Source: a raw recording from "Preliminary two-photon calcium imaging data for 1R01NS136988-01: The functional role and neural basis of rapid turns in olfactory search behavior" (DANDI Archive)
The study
In the fruit fly's central complex, GLNO neurons relay self-motion information through the paired noduli to the compass (EPG) neurons, which track heading. The authors image left and right GLNO neurons in tethered flying flies during mechanical or visual stimulation simulating rotation at different speeds, to ask how mechanosensation helps estimate self-rotation during rapid flight turns (saccades).

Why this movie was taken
It is one of many sessions, here with visual yaw motion, in a 3-day-old female Drosophila (sub-24; UAS-GCaMP7f;UAS-tdTomato x R76E11-Gal4). Nobody chose it for what it shows. Left panel: GCaMP7f, brighter with calcium. Right panel: tdTomato, an activity-independent reference, same field (channels assigned from their dynamics; file labels appear swapped). The two noduli lie one above the other; which is the fly's left is not stated, and the picture may be rotated or mirrored. The excerpt lasts 59.67 s: raw frames 1926-2867 of 3104, six averaged per frame, about 0.38 s apart. Background subtracted, smoothed, enlarged 4x; fixed contrast per panel; no motion or bleaching correction. Stimulus times, wing movements and scale are not given.

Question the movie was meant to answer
Does calcium in the GLNO neurons of each nodulus change during visual yaw motion in flight, and how do the two sides compare?

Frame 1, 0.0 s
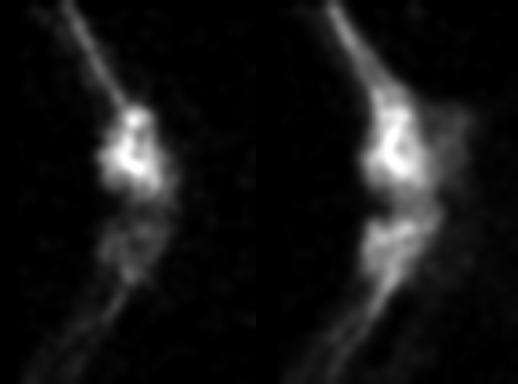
GLNO neurons carry self-motion information into the paired noduli of the fly's central complex. From other work, they receive input in the lateral accessory lobe and gall, and in the noduli they contact PEN neurons, which help shift the EPG heading bump as the fly turns. A difference in drive between the two sides could therefore signal the direction and speed of rotation. This session asks whether visual yaw motion changes calcium on each side during flight.

Here the GLNO terminals fill two adjacent noduli, each joined to a thin neurite tract leading away from the midline, presumably toward the lateral neuropils. At this moment the system is lopsided: GCaMP7f is intense in the upper nodulus but faint in the lower, where only weakly glowing arbor is visible. tdTomato also favours the upper nodulus but marks the lower one clearly, so unequal labelling or focus explains only part of the difference. The upper terminals probably hold more calcium and are the more active side. One frame cannot show whether yaw motion caused this, whether it is tonic activity, or whether the two reporters are simply expressed in different proportions on each side. Changes in each nodulus relative to its own tdTomato will be the better test.

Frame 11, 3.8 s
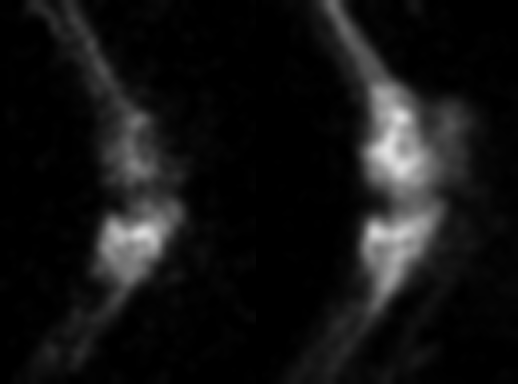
The GLNO neurons swap sides: the upper nodulus loses most of its calcium and the lower one takes over. For nearly three seconds the upper terminals held strong GCaMP7f, with only modest fluctuation, and the lower ones stayed near baseline. The upper side then sags first: by 3.4 s it has lost more than a third of its signal while the lower arbor is still dim. Only at 3.8 s is the lower arbor filled with signal, and the upper one a faint mesh. tdTomato keeps both shapes and changes much less, so tissue movement cannot explain opposite changes this large. The swap also rules out fixed expression differences as the main cause of the earlier asymmetry.

The lower side rises within one averaged frame, and the upper side falls at about the pace the indicator allows (half-decay near 0.3 s in fly visual neurons [PMC10060165]), so drive to the upper neurons probably dropped sharply, slightly before drive to the lower ones rose. Probably each side prefers one yaw direction and the rotation reversed. Mutual inhibition could sharpen the switch. A self-generated turn is a real alternative, because in walking flies PEN calcium flips between the noduli with turns even in darkness [PMC5440168]; without stimulus or wing records, these remain open.

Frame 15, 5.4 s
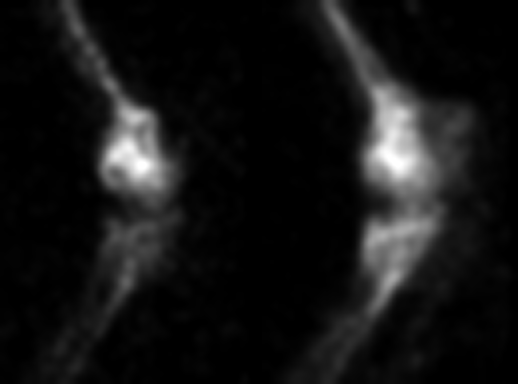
The GLNO pair switches back: the lower neurons lose their calcium and the upper ones regain it, so lower dominance lasted only about a second. The lower terminals stay strongly loaded through 4.6 s, when GCaMP7f in the upper arbor is just starting to recover. By 5.0 s both noduli are at intermediate levels, and by 5.4 s the upper one is intense and the lower one a faint mesh. The upper neurite brightens along with its terminals, so calcium rises in the axon too, as expected if spiking increased. tdTomato in the upper nodulus brightens slightly, from small movement or crosstalk, but far too little to explain the reversal.

The overlap at 5.0 s need not mean co-activation, because residual calcium and indicator decay on one side would blur into the rise on the other. The return strengthens the case for opponent drive, probably through opposite yaw preferences. A brief stimulus reversal or a self-generated turn could each have produced this short episode.

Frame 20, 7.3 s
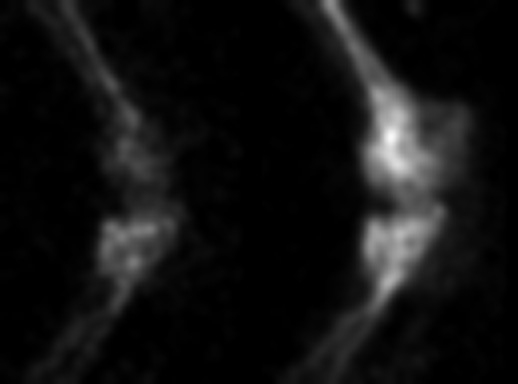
The upper GLNO neurons lose their drive again, and this time the handover has a clear gap: they fall quiet well before the lower neurons take over. Upper GCaMP7f holds through 5.7 s, is slightly weaker by 6.1 s, and fades through 6.5 s to a dim mesh at 6.9 s. At that point the lower arbor is still at the low level it has held since 5.4 s; only at 7.3 s does it brighten, and moderately. tdTomato changes far less in both noduli.

Indicator decay tends to create false overlap, so a moment when both sides are low probably reflects a real pause in strong drive to either. It lengthens the brief upper-first step seen at 3.4 s. The two sides are therefore not locked in a strict seesaw, and mutual inhibition alone would not readily explain the delay. Yaw slowing, stopping and then starting the other way would fit, with each side reporting its preferred direction, as would a pause between turns. The lower neurons may still be climbing, so their weaker signal need not mean weaker drive.

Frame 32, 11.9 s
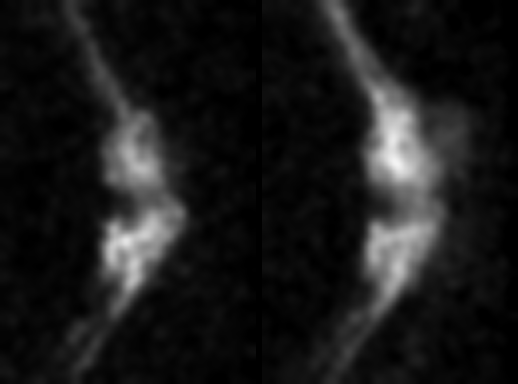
The lower GLNO neurons complete their takeover, lose part of their drive, yield a brief lead to the upper ones, and then rise again alongside them. Their GCaMP7f peaks near 8.4 s, confirming that they were still climbing at 7.3 s, and stays high through 9.2 s. It then drops by about a third within two averaged frames and hovers there until 10.3 s. A step down to a lower level fits weaker drive better than smooth adaptation. The upper terminals remain quiet throughout, so a partial drop on one side does not automatically release the other.

At 11.1 to 11.5 s the upper arbor has recovered moderately and leads a weak lower one, but by 11.9 s the lower is strong again while the upper keeps its signal. tdTomato shows only a modest shift, too little to explain this; background is raised in both channels at this point, but by far less than either nodulus gained. Residual calcium after a fast reversal could contribute, but earlier the silenced side faded almost fully over a similar interval, so some shared drive is possible. The pair may therefore not be strictly opponent: a non-directional input, such as flight state or a self-generated movement, could add to yaw-direction signals.

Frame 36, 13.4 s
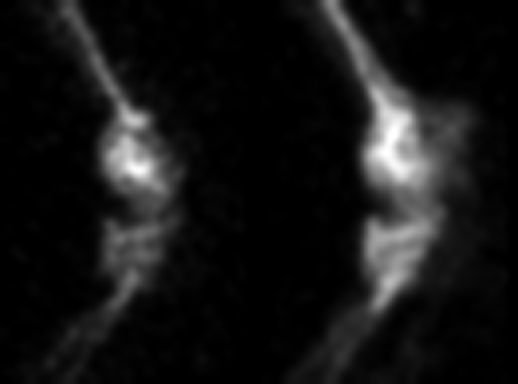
The GLNO pair resolves its overlap into another handover, this time back to the upper neurons. The lower terminals still dominate at 12.2 s, while the upper ones keep moderate calcium. By 12.6 s the lower GCaMP7f is falling as the upper rises, leaving the two nearly matched. At 13.0 s the upper neurons clearly lead, and by 13.4 s the lower arbor is a dim mesh. The upper neurite brightens with its terminals, as at 5.4 s, consistent with renewed activity along the axon. tdTomato in the upper nodulus brightens only slightly and the lower barely changes, so the opposite calcium changes are real.

Opponent drive again fits best, probably from yaw reversing direction. The earlier overlap was brief, and the upper calcium dipped slightly before climbing, so a short lower-side burst interrupting an upper-side response could explain much of it. The case for shared, non-directional drive is therefore weaker than I suggested at 11.9 s, though not excluded.

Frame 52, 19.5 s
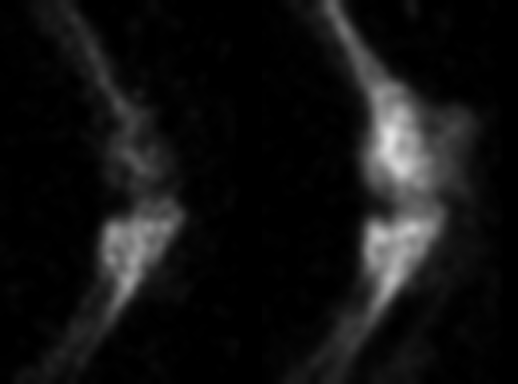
The upper GLNO neurons dominate for about six seconds, but the lower ones take a slight, momentary lead partway through before taking over for good. Upper GCaMP7f peaks at 13.8 s and eases only slightly through 15.3 s, while the lower arbor sinks below its 13.4 s level, so that dim mesh still held residual calcium or some tonic activity. The upper terminals then lose most of their signal within two averaged frames; at 16.1 s they are dim and the lower ones, moderately raised, edge ahead. By 16.4 s the upper side is already recovering. It is strong again at 17.6 s, weakens at 18.4 s, is overtaken at 19.1 s and is nearly quiet by 19.5 s, when the lower terminals are moderately loaded.

The aborted handover suggests graded drive rather than a two-state flip: probably yaw slowed or briefly reversed, or a self-generated turn intervened. The lower side never became strongly loaded, so it probably received only weak or very short drive. Its decline while the upper peaks fits opponent inhibition, though slow indicator decay could contribute. tdTomato varies weakly in the same direction as GCaMP7f on each side, which points to some crosstalk, but the calcium swings are far larger.

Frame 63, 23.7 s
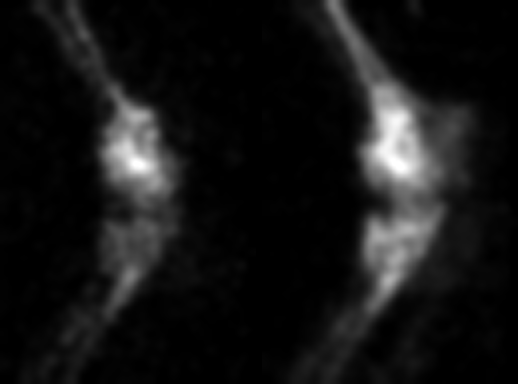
The lower GLNO neurons complete their takeover, hold it strongly for about three seconds with one falter, then abruptly yield to the upper side. Their GCaMP7f climbs to a strong level by 20.3 s and stays high through 21.8 s while the upper arbor remains dim. At 22.2 s the lower signal drops partway as the upper rises modestly; within the next averaged frame both changes have reversed. By 23.7 s the upper terminals are intense and the lower ones weak.

The dip mirrors the upper side's falter at 16.1 s, so partial exchanges can interrupt either side's lead. That fits a shared, graded yaw signal read with opposite signs better than a fault in one side's input; a brief slowing or a self-generated turn could produce it. The lower tdTomato changes only slightly through the dip, arguing against movement. The upper tdTomato brightens with the final switch, probably partly from crosstalk, but far less than GCaMP7f. Two strands of the upper tract are clear at 23.7 s. They were also visible at 3.8 and 7.3 s beside quiet terminals, so they reflect anatomy rather than activity and fit a side served by two GLNO cells, as the fly connectome's total of four suggests [PMC9477501].

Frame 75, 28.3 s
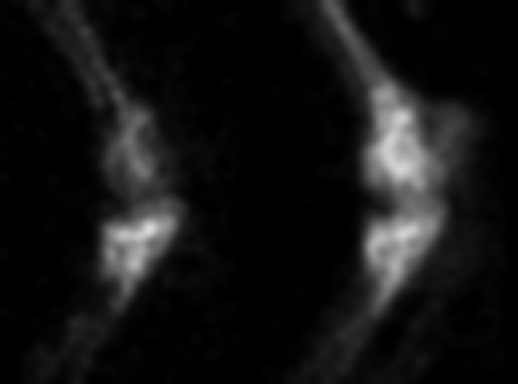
The upper GLNO neurons keep the lead for over four seconds, then lose it to the lower ones within one averaged frame. Upper GCaMP7f stays intense from 23.7 through 27.5 s, with a passing dip of about a fifth near 25.6 s and a modest decline at the end. Meanwhile the lower terminals and their neurite keep fading, until the arbor is barely visible at 26.8 to 27.5 s. By 28.3 s the lower arbor is strongly loaded and the upper one a dim mesh. Upper tdTomato dims somewhat with the switch, but far less than GCaMP7f.

Most of the lower side's loss came within half a second of the handover; what remains is a small residue that takes over two seconds to go. That tail is slower than indicator decay alone would predict, so tonic activity may be withdrawn or suppressed while the opposite side is driven. Lower tdTomato also dims over the same period, slightly more than crosstalk would account for, so a small focus change may exaggerate the tail. The fast rise from this low point shows that any suppression lifts quickly, as expected if yaw reversed abruptly; rebound from inhibition could add to it, but this is a guess.

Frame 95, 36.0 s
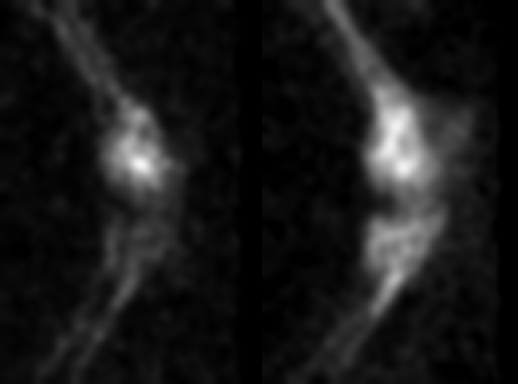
The GLNO pair is less one-sided here than it first appears: the lower neurons hold the lead most of the time, but the upper ones seize it twice before taking over again. Lower GCaMP7f sags from 29.1 s as the upper begins to climb, and by 29.8 s the upper terminals are strong and the lower ones weak. The lower side regains its lead at 30.6 s and is strong at 31.0 s. A second exchange at 31.7 to 32.1 s again puts the upper side ahead, though the lower stays moderately loaded. Both episodes last under a second; brief yaw reversals would fit, as could self-generated turns.

The lower terminals then rebound to their strongest level here at 33.3 s, perhaps from stronger drive or relief from adaptation. From 34.8 s they sag for two averaged frames while the upper arbor stays at its faintest, so the lower drive weakened before the upper side was engaged. By 35.6 s the upper neurons have edged ahead and by 36.0 s they clearly lead. Background noise is raised in both channels then, making exact levels less reliable, but the opposite GCaMP7f changes are much larger.

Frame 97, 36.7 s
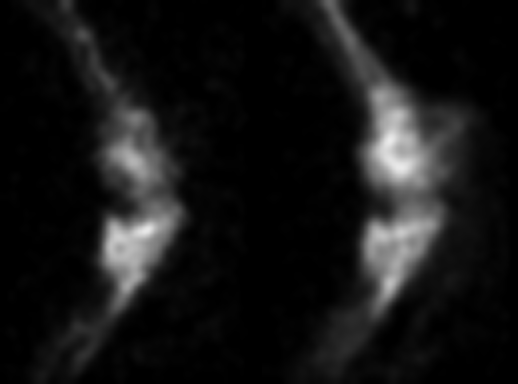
The upper GLNO neurons give up the lead almost as soon as they gain it, so the takeover at 36.0 s was a brief excursion rather than a sustained switch. At 36.3 s upper GCaMP7f is still intense, if anything stronger, while the lower arbor has already filled to a moderate level. By 36.7 s the lower terminals are strongly loaded and lead, with the upper ones down to an intermediate level.

The lower side thus began to rise before the upper visibly fell, unlike the gap at 6.9 s. Some simultaneous drive is possible, but a fast reversal within one averaged frame, plus slow indicator decay, would look the same. tdTomato recovers slightly in the lower nodulus and shows a small focus shift in the upper, too little to explain the exchange. A short yaw reversal or a self-generated turn probably interrupted a longer lower-side response, much like the upper side's brief lead at 32.1 s but stronger.

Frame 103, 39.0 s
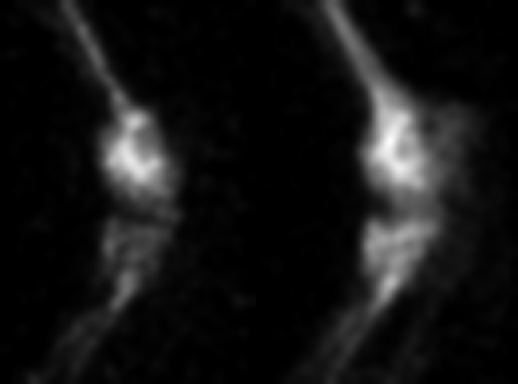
The GLNO pair passes the lead back to the upper neurons in two stages: a gradual loss of lower-side drive, then a fast switch. Lower GCaMP7f peaks at 37.1 s and sags through 38.3 s, while the upper arbor only fluctuates at a dim-to-moderate level. By 38.6 s the two noduli are nearly balanced. Within the next averaged frame the upper terminals and their neurite become intense, and the lower arbor drops to a dim mesh.

The sag is smoother than the stepped decline near 9.6 s and, over more than a second, fits weakening drive or adaptation better than abrupt shutoff. The lower side also weakened ahead of the 36.0 s exchange. Yaw slowing and then reversing would produce this sequence. The final step moves both sides in opposite directions, as expected from opponent drive, perhaps sharpened by inhibition; a self-generated turn could also trigger it. tdTomato changes only modestly, so movement cannot explain the exchange. The lower side's resumed lead lasted only about two seconds, so the "longer response" I inferred at 36.7 s was itself short-lived after the interruption.

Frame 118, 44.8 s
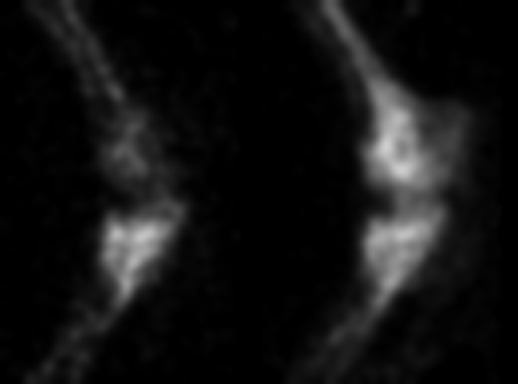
The upper GLNO neurons hold the lead for about five seconds with one near-exchange, then lose it to the lower ones between 44.0 and 44.8 s. Upper GCaMP7f stays strong through 40.5 s and dips slightly at 40.9 s. At 41.7 s it falls sharply as the lower terminals rise, until the two are almost balanced; within the next averaged frame the upper side is strong again. The lower arbor, faintest near 40.2 s, does not sink back: from 41.7 s it hovers above its earlier floor, generally rising when the upper weakens, as at 42.8 s. By 44.8 s the lower terminals are loaded and the upper arbor is a dim mesh.

This raised lower level outlasts what indicator decay from one brief burst would readily leave. Since its fluctuations mostly oppose the upper side's, rapid small yaw reversals fit well; some shared drive, or weakened suppression of the lower side, could also contribute. The final exchange again fits reversed yaw or a self-generated turn. Upper tdTomato dims and neighbouring tissue shifts slightly, suggesting a small focus change, too little to explain the swap.

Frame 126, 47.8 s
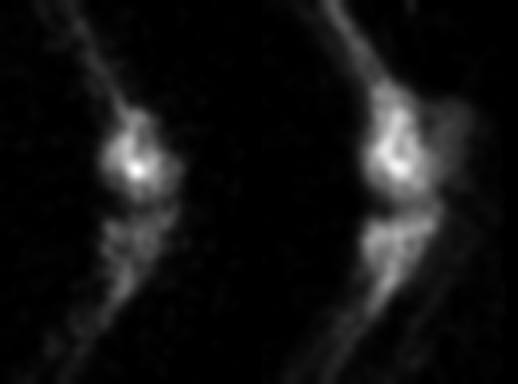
The lower GLNO neurons hold the lead for about two and a half seconds, then yield abruptly to the upper ones. Their GCaMP7f peaks at 45.9 s and stays fairly strong through 47.0 s while the upper arbor is mostly dim. At 47.4 s the lower signal drops partway as the upper begins to rise, and in the next averaged frame the upper terminals become intense and the lower arbor falls to a weak mesh. Unlike the 39.0 s handover, there is no long sag: the whole exchange takes about two averaged frames, and a reversal partway through the first would produce its intermediate levels. A yaw reversal or a self-generated turn would fit.

At 45.9 s the upper terminals also rise modestly with the lower ones, hinting at brief shared drive, but background is slightly raised in both channels then, so this is weak evidence. tdTomato changes only modestly on either side, so the final exchange is real. The upper neurite remains dim despite its loaded terminals. It also brightened one averaged frame after its terminals at 5.0 to 5.4 s, so axonal calcium probably follows terminal calcium with a lag, though a focus shift could contribute.

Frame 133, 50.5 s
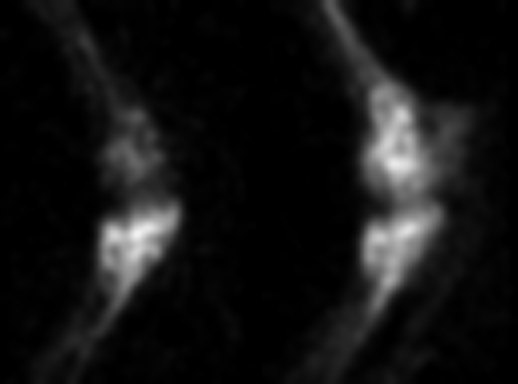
The GLNO pair exchanges the lead three times in about two seconds, with the lower neurons ending strongly on top. Upper GCaMP7f peaks at 48.2 s, then falls as the lower terminals rise, and by 49.0 s the lower side leads. The upper neurons recover to a weaker second peak by 49.7 s while the lower ones lose signal. At 50.1 s the lower neurons retake a slight lead, and by 50.5 s their arbor is intense and the upper one a dim mesh.

The early swings are only partial. Calcium has crossed most of its range within one averaged frame before, as at 28.3 s, so indicator speed alone is not the limit; weaker drive, or alternation faster than the averaged frames, is more likely. Fast yaw reversals or self-generated turns would fit. tdTomato changes little, so movement cannot explain the alternation.

Intermediate levels on both sides can thus arise from rapid opponent exchanges, without any need for the shared drive considered at 44.8 s.

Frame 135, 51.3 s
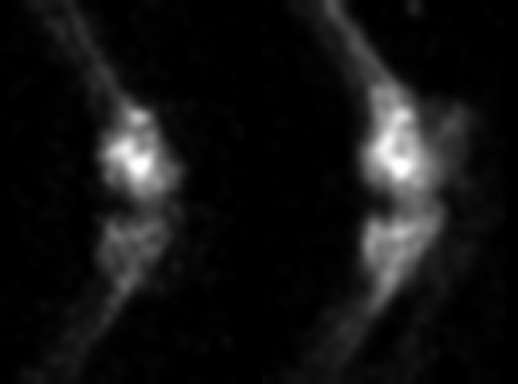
The upper GLNO neurons retake the lead in one fast step, ending a lower-side response that was strong for only two averaged frames. Lower GCaMP7f is already slightly weaker at 50.9 s, while the upper arbor remains a dim mesh. By 51.3 s the upper terminals are intense and the lower arbor has lost about half of its signal. Its neurite dims as well. A yaw reversal fits best, though a self-generated turn remains possible. tdTomato brightens modestly in the upper nodulus and dims slightly in the lower, probably through crosstalk or a small focus shift, so the much larger calcium exchange is real.

The upper side thus climbed most of its range within about 0.4 s, which supports weaker drive or faster alternation, rather than indicator speed, as the reason for the partial swings before 50.5 s. The strong lower response was also brief, so a large swing does not require a sustained push in one direction.

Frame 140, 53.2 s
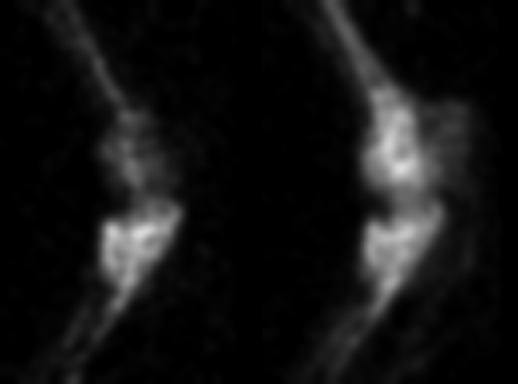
The GLNO pair passes the lead back to the lower neurons, this time by a graded crossover rather than a single step. Upper GCaMP7f is strongest at 51.6 s, while the lower arbor fades to its faintest. From 52.0 s the upper terminals lose signal as the lower ones gain it. The two are close to balanced by 52.8 s, with the lower slightly ahead, and by 53.2 s the lower arbor is strongly loaded and the upper one a dim mesh.

Both sides have swung faster than this, so indicator kinetics alone do not readily explain the slow crossing. Drive probably shifted gradually, as if yaw slowed smoothly through zero and reversed; brief alternations within frames, or a self-generated turn, could look similar. Upper tdTomato dims modestly, far less than GCaMP7f. The upper neurite stays visible beside its quiet terminals, again as expected if axonal calcium changes more slowly than terminal calcium.

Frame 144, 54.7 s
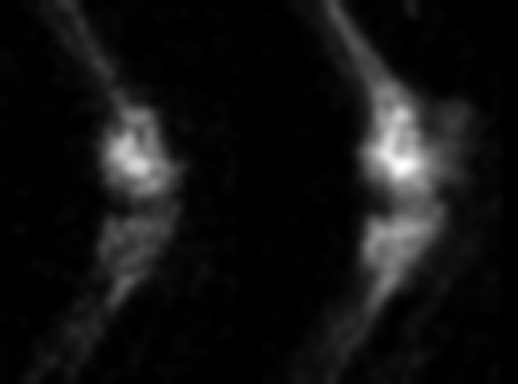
The lower GLNO neurons hold the lead for about a second, then hand it back to the upper ones at an accelerating pace. Lower GCaMP7f peaks near 53.6 s as the upper arbor fades to its faintest here, so the upper side was still clearing calcium at 53.2 s. The lower signal holds through 53.9 s and drops by about a third at 54.3 s, when the upper terminals begin to fill. By 54.7 s the upper arbor is intense and the lower one a weak mesh.

This closely resembles the handover at 47.8 s: sustained lower drive, then an exchange spread over two averaged frames, rather than the longer sag before 39.0 s. Yaw slowing just before it reverses would fit, but a reversal partway through the 54.3 s average could produce the same intermediate levels; a self-generated turn also remains possible.

Upper tdTomato brightens and lower tdTomato dims, but much less than GCaMP7f. The brightest patch of upper calcium coincides with the brightest tdTomato, so it probably marks dense arbor rather than a specially active compartment.

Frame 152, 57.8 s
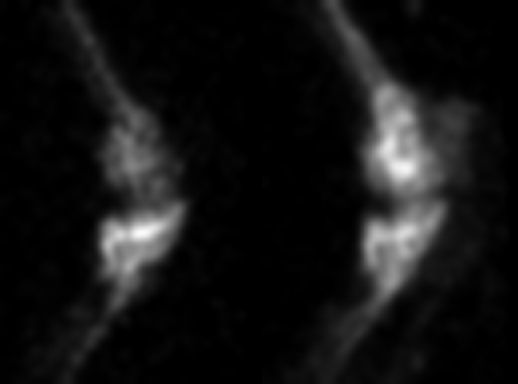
The GLNO pair exchanges the lead three times in about two seconds, ending with an abrupt swing that leaves the lower neurons on top. Upper GCaMP7f strengthens at 55.1 s and stays high at 55.8 s while the lower arbor fades to its faintest here, so both sides were still settling at 54.7 s. In the next averaged frame the two meet at matched, moderate levels, and at 56.6 s the lower side leads while the upper keeps about half of its range. The upper terminals are strong again by 57.0 s and intense at 57.4 s, yet by 57.8 s they are dim and the lower ones strongly loaded.

The last swing carries both sides most of the way across within one averaged frame, so the incomplete first exchange probably reflects weaker drive, or alternation blurred within frames. Yaw slowing through a weak reversal, then reversing sharply, would fit; self-generated turns remain possible. tdTomato varies modestly with GCaMP7f on each side, far too little to explain these opposite changes.

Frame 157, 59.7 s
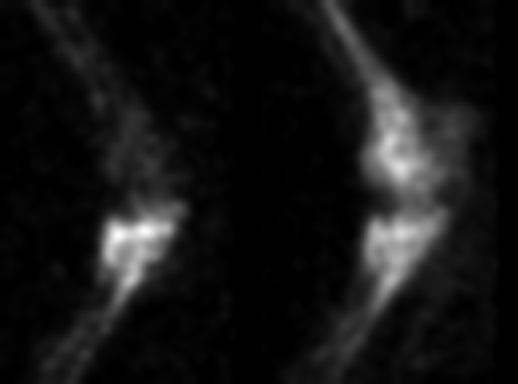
The lower GLNO neurons keep the lead to the end of the excerpt, while the upper ones clear their remaining calcium. Lower GCaMP7f rises further by 58.1 s, eases slightly through 58.9 s, and is still strong at 59.7 s, with its neurite clearer than before. The upper arbor loses most of its signal by 58.5 s and then drifts slightly lower until it is barely visible.

Steady drive to the lower side, probably from yaw held in its preferred direction, fits best. The upper side's fall has a half-time of roughly 0.3 s, close to the indicator's own decay in fly neurons [PMC10060165], so it needs no extra suppression: drive probably just stopped. Upper tdTomato also dims and changes shape somewhat, so crosstalk or a small focus shift may account for part of the final fading.

Across the excerpt, the two sides mostly alternate, with graded and occasionally overlapping exchanges. That supports opponent signals, but without stimulus or wing records it cannot separate visual yaw from self-generated turns.

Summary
GLNO neurons carry self-motion signals into the paired noduli, where, from other work, they contact PEN neurons [PMC9477501] that help shift the EPG heading bump. Over this minute, calcium alternated between the two sides: the lead changed 29 times, each side led about half the time, and the two signals were strongly anticorrelated (r about -0.85). The upper terminals led at 0.0 s, the lower took over by 3.8 s, and the upper returned by 5.0 to 5.4 s. Leads lasted from a fraction of a second to about five seconds. The longest upper leads ran from 23.7 to 27.9 s and from 39.0 to 44.0 s, the longest lower lead from 19.1 to 23.3 s. The upper side also dominated about 13 to 19 s apart from a momentary loss at 16.1 s, and the lower side most of 28.3 to 35.2 s apart from two brief upper leads (29.8 to 30.2 and 31.7 to 32.1 s). Exchanges were rapid around 48 to 58 s, and the lower side ended on top at 59.7 s. Some switches crossed most of the range within one averaged frame (28.3, 57.8 s), others were graded (53.2 s), and some leads faltered partway (22.2, 41.7 s). tdTomato rose and fell with GCaMP7f on each side, probably mainly from crosstalk, but by far less, and the tissue barely moved. Opponent drive, probably from opposite yaw preferences, fits best, with inhibition between sides possible but untested.

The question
The movie answers this partly. Calcium clearly changes in both noduli during the session, and the sides mostly move in opposite directions: upper high at 0.0 and 13.8 s, lower high at 33.3 and 59.7 s, with tdTomato visible in both throughout. The opposition is imperfect: both sides carry signal at 11.9 and 36.3 s, and both were low at 6.9 s. Without stimulus times or wing records, the movie cannot show that visual yaw caused the changes or which direction each side prefers. Alternation by itself is not proof of a visual response: GLNO signals also oppose each other in a session of the same dataset with mechanosensory stimulation, and in walking flies PEN calcium flips between the noduli with self-generated turns in darkness [PMC5440168]. Anatomical left and right are also unassigned, and fixed contrast with unequal labelling prevents comparing absolute response strength between sides.

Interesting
First, after a fast drop, the quiet side can keep fading for over two seconds while the other leads (24.1 to 26.8 s). This could mean that tonic activity is withdrawn or actively suppressed. Confidence is low: the residue is small, the lower tdTomato dims with it, and other falls (after 57.4 s) are about as fast as the indicator itself. Recording voltage, or silencing one side while imaging the other, would test it.

Second, the lower side sometimes weakens for about a second before the upper side takes over (9.6 to 11.1, 34.8 to 36.0, 37.5 to 39.0 s), whereas other handovers take one or two averaged frames (47.8, 54.7 s). Yaw slowing before reversal, or adaptation, could explain this. The pattern is fairly clear but its cause is uncertain; constant-velocity steps compared with smooth sinusoidal yaw would separate them.

Third, the sides are sometimes jointly low (6.9 to 7.3 s) or jointly raised (11.9 to 12.6, 36.3 to 36.7, 45.9 s), hinting at a non-directional input such as flight state. Confidence is low, because averaging and indicator decay can mimic overlap, and background was raised during parts of all three overlaps, though by less than the signals gained. Faster imaging with wingbeat tracking, comparing the summed and differenced signals of the two sides in flight and rest, would test it.

